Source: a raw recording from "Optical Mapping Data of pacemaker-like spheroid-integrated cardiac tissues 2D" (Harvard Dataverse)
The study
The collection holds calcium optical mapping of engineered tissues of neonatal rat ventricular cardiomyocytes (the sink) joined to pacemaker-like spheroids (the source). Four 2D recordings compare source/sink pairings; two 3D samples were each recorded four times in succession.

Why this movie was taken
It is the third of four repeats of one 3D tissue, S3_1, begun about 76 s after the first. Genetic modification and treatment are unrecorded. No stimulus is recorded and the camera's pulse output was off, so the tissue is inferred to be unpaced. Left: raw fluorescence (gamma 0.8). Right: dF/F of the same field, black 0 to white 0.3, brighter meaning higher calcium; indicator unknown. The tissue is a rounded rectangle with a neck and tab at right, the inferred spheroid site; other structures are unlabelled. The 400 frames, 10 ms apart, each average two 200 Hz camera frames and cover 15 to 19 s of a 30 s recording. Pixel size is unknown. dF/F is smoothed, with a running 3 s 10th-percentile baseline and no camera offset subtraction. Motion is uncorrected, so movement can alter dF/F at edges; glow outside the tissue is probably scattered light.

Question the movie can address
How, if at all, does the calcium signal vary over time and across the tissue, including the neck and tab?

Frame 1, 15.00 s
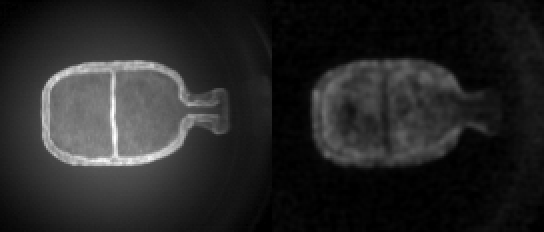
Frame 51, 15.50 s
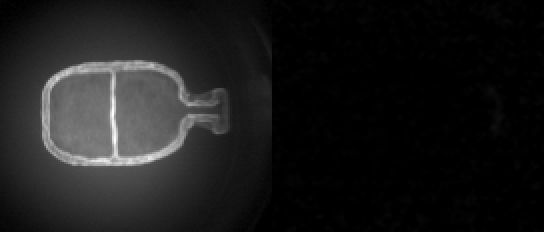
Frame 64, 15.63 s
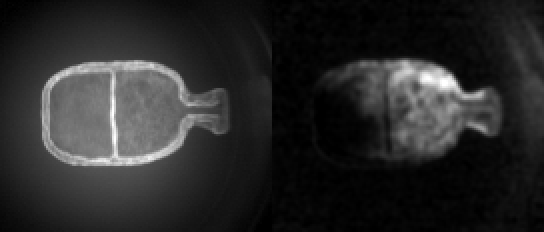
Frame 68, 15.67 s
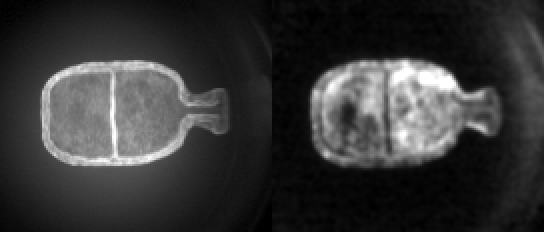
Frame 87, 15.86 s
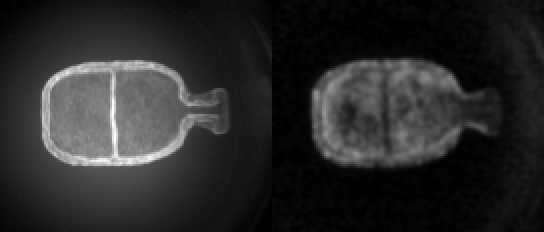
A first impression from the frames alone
A dim calcium build-up lasting about 100-160 ms precedes the steep wave. Seen: faint tab signal at 15.50, 16.48, 17.51 and 18.43 s, while the body is silent, comes before each steep invasion. Once steep, the front needs only about 30 ms to reach the shoulder, so most of the delay lies in the source. Established: sinoatrial cells can show late diastolic local calcium release, and a small source loaded by a large sink can be slow to reach threshold. Inference: the build-up may be a subthreshold calcium rise, early firing of a few weakly visible cells, or slow recruitment under load. Calcium alone cannot separate these.

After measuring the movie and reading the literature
Faint calcium ramp precedes each engineered heartbeat wave
In one lab-grown heart tissue, all 15 recorded beats began with the far edge of a small side tab brightening faintly and gradually for roughly 0.1 to 0.2 seconds, before a fast calcium wave crossed the main tissue.

The test that would say what this signal is, voltage recorded in the tab, cannot be run on this dataset. What follows is firm on the signal and open on its cause.

Each of 15 beats in four successive recordings of one tissue is preceded by a dim calcium rise at the far rim of the small tab, while the body is silent. The rim crosses 0.5% dF/F a median 144 ms before the shoulder's half-rise, the upper corner 110 ms and the upper neck 62 ms. The corner leads the neck, and the neck the shoulder, in 15 of 15. The rim leads the corner in 15 of 15, but by less than one frame in 3. The first reader's observation holds, though measured to the neck's own start the dim phase is nearer 83 ms.

Processing did not create it. It is visible in single beats, present in the raw panel, and ramp-like in 15 of 15 single beats, so averaging beats did not draw the ramp. Two-frame averaging blurs by 10 ms at most, and the body, processed alike, takes about 20 ms from 5% to 50% of peak against 130 ms at the rim. Control boxes exceed 0.5% in 0 of 120. No tab shift is measured during the foot; my estimator under-reads imposed shifts about twofold, but imposed shifts do not reproduce the rise. Local deformation is not excluded. The rim precedes the glow outside the tissue in 15 of 15, though glow probably inflates the rim's later steep step. Each excerpt is 4 s of a 30 s recording, so beats outside it are unknown.

My best reading is gradual recruitment of a small source that accelerates into a large sink (50%). The ordered spread and the nearly constant neck-to-shoulder step (SD 1.7 ms) favour it. Against it, the ramp is nearly simultaneous along the rim, has no fixed starting end (lower end first in 6 of 15) and varies in onset (SD 19 ms). A subthreshold calcium rise fits that part as well (30%). A group of cells firing together with a body-like rise fits worse in 15 of 15. A link to cycle length failed a baseline-free check.

The nearest paper opened, PMC6864514, reports slower calcium propagation in TBX18 than in control spheroids pacing ventricular sheets; I saw no foot in the passages read. Pre-beat local calcium release is described for sinoatrial tissue. What is left as new is one tissue's description. Modification is unknown and no control was available, so nothing here ties it to pacemaker engineering.

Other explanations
1. Subthreshold diastolic calcium rise in rim cells that fire only with the main wave: about 30%. For: near-linear ramp in 15/15 single beats, nearly simultaneous rim, variable start, second steep step. Against: corner and neck show ordered spread; no voltage; cell type and modification unknown.
2. Deeper or out-of-focus cells (spheroid) firing fully but giving little light to rim pixels: about 15%, overlapping the lead. Dictionary fit did not discriminate; synchronous firing is disfavoured by shape.
3. Scattered light: under 3% for the foot; rim precedes the halo and the bright spot outside the tissue in 15/15, and corner precedes both in 15/15. A source outside the cropped field cannot be tested. Scatter probably inflates the rim's later steep step (rim and halo decays overlap).
4. Motion: about 1%; imposed whole-tab shifts do not reproduce the rise. Local deformation or focus change is not excluded by that test.
5. Smoothing, baseline or averaging: excluded as the cause. Spatial smoothing cannot make a pre-beat signal where nothing else is active; foot is in raw panel and single beats; two-frame averaging blurs by at most 10 ms.

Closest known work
Nearest opened: PMC6864514 (passages). TBX18 spheroids of neonatal rat ventricular myocytes joined to NRVM sinks, Rhod-2 optical mapping. Same: engineered source pacing a large sink; slower calcium propagation in the TBX18 source (6.5 vs 10.9 cm/s in control spheroids). Differs: 2D cultures, activation maps; no pre-wave foot in the passages read; figures and videos not seen. Left as new: only the description of a dim, gradual pre-wave signal in the tab of one 3D tissue.
PMC9780451 (opened in passages): numerical node model that cites intact-node recordings where some cells generate only local calcium releases preceding AP-induced transients in neighbours. Differs: native node, single-cell scale.
PMC9665107 (Bychkov 2020): could not be opened; known here only as cited.
PMC4244803 (opened in passages): source-sink review, slow SAN upstroke.
PMC6698704 (opened in passages): dual voltage-calcium mapping of mouse node, upstroke-midpoint activation times; the method that would decide.
PMC3695077, PMC5612473 (abstracts only): diastolic local calcium releases in isolated sinoatrial cells.

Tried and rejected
Motion: no shift measured in 15/15, estimator under-reads about twofold but imposed shifts do not give the rise. Smoothing, baseline and beat averaging. Scattered light from the visible field. Single synchronous early group with body-like rise. Fixed starting point in the rim (6/15 from below). Cycle-length dependence: strong by threshold (corner rho 0.87), not significant baseline-free, dropped. Shifted-transient dictionary: not discriminating.

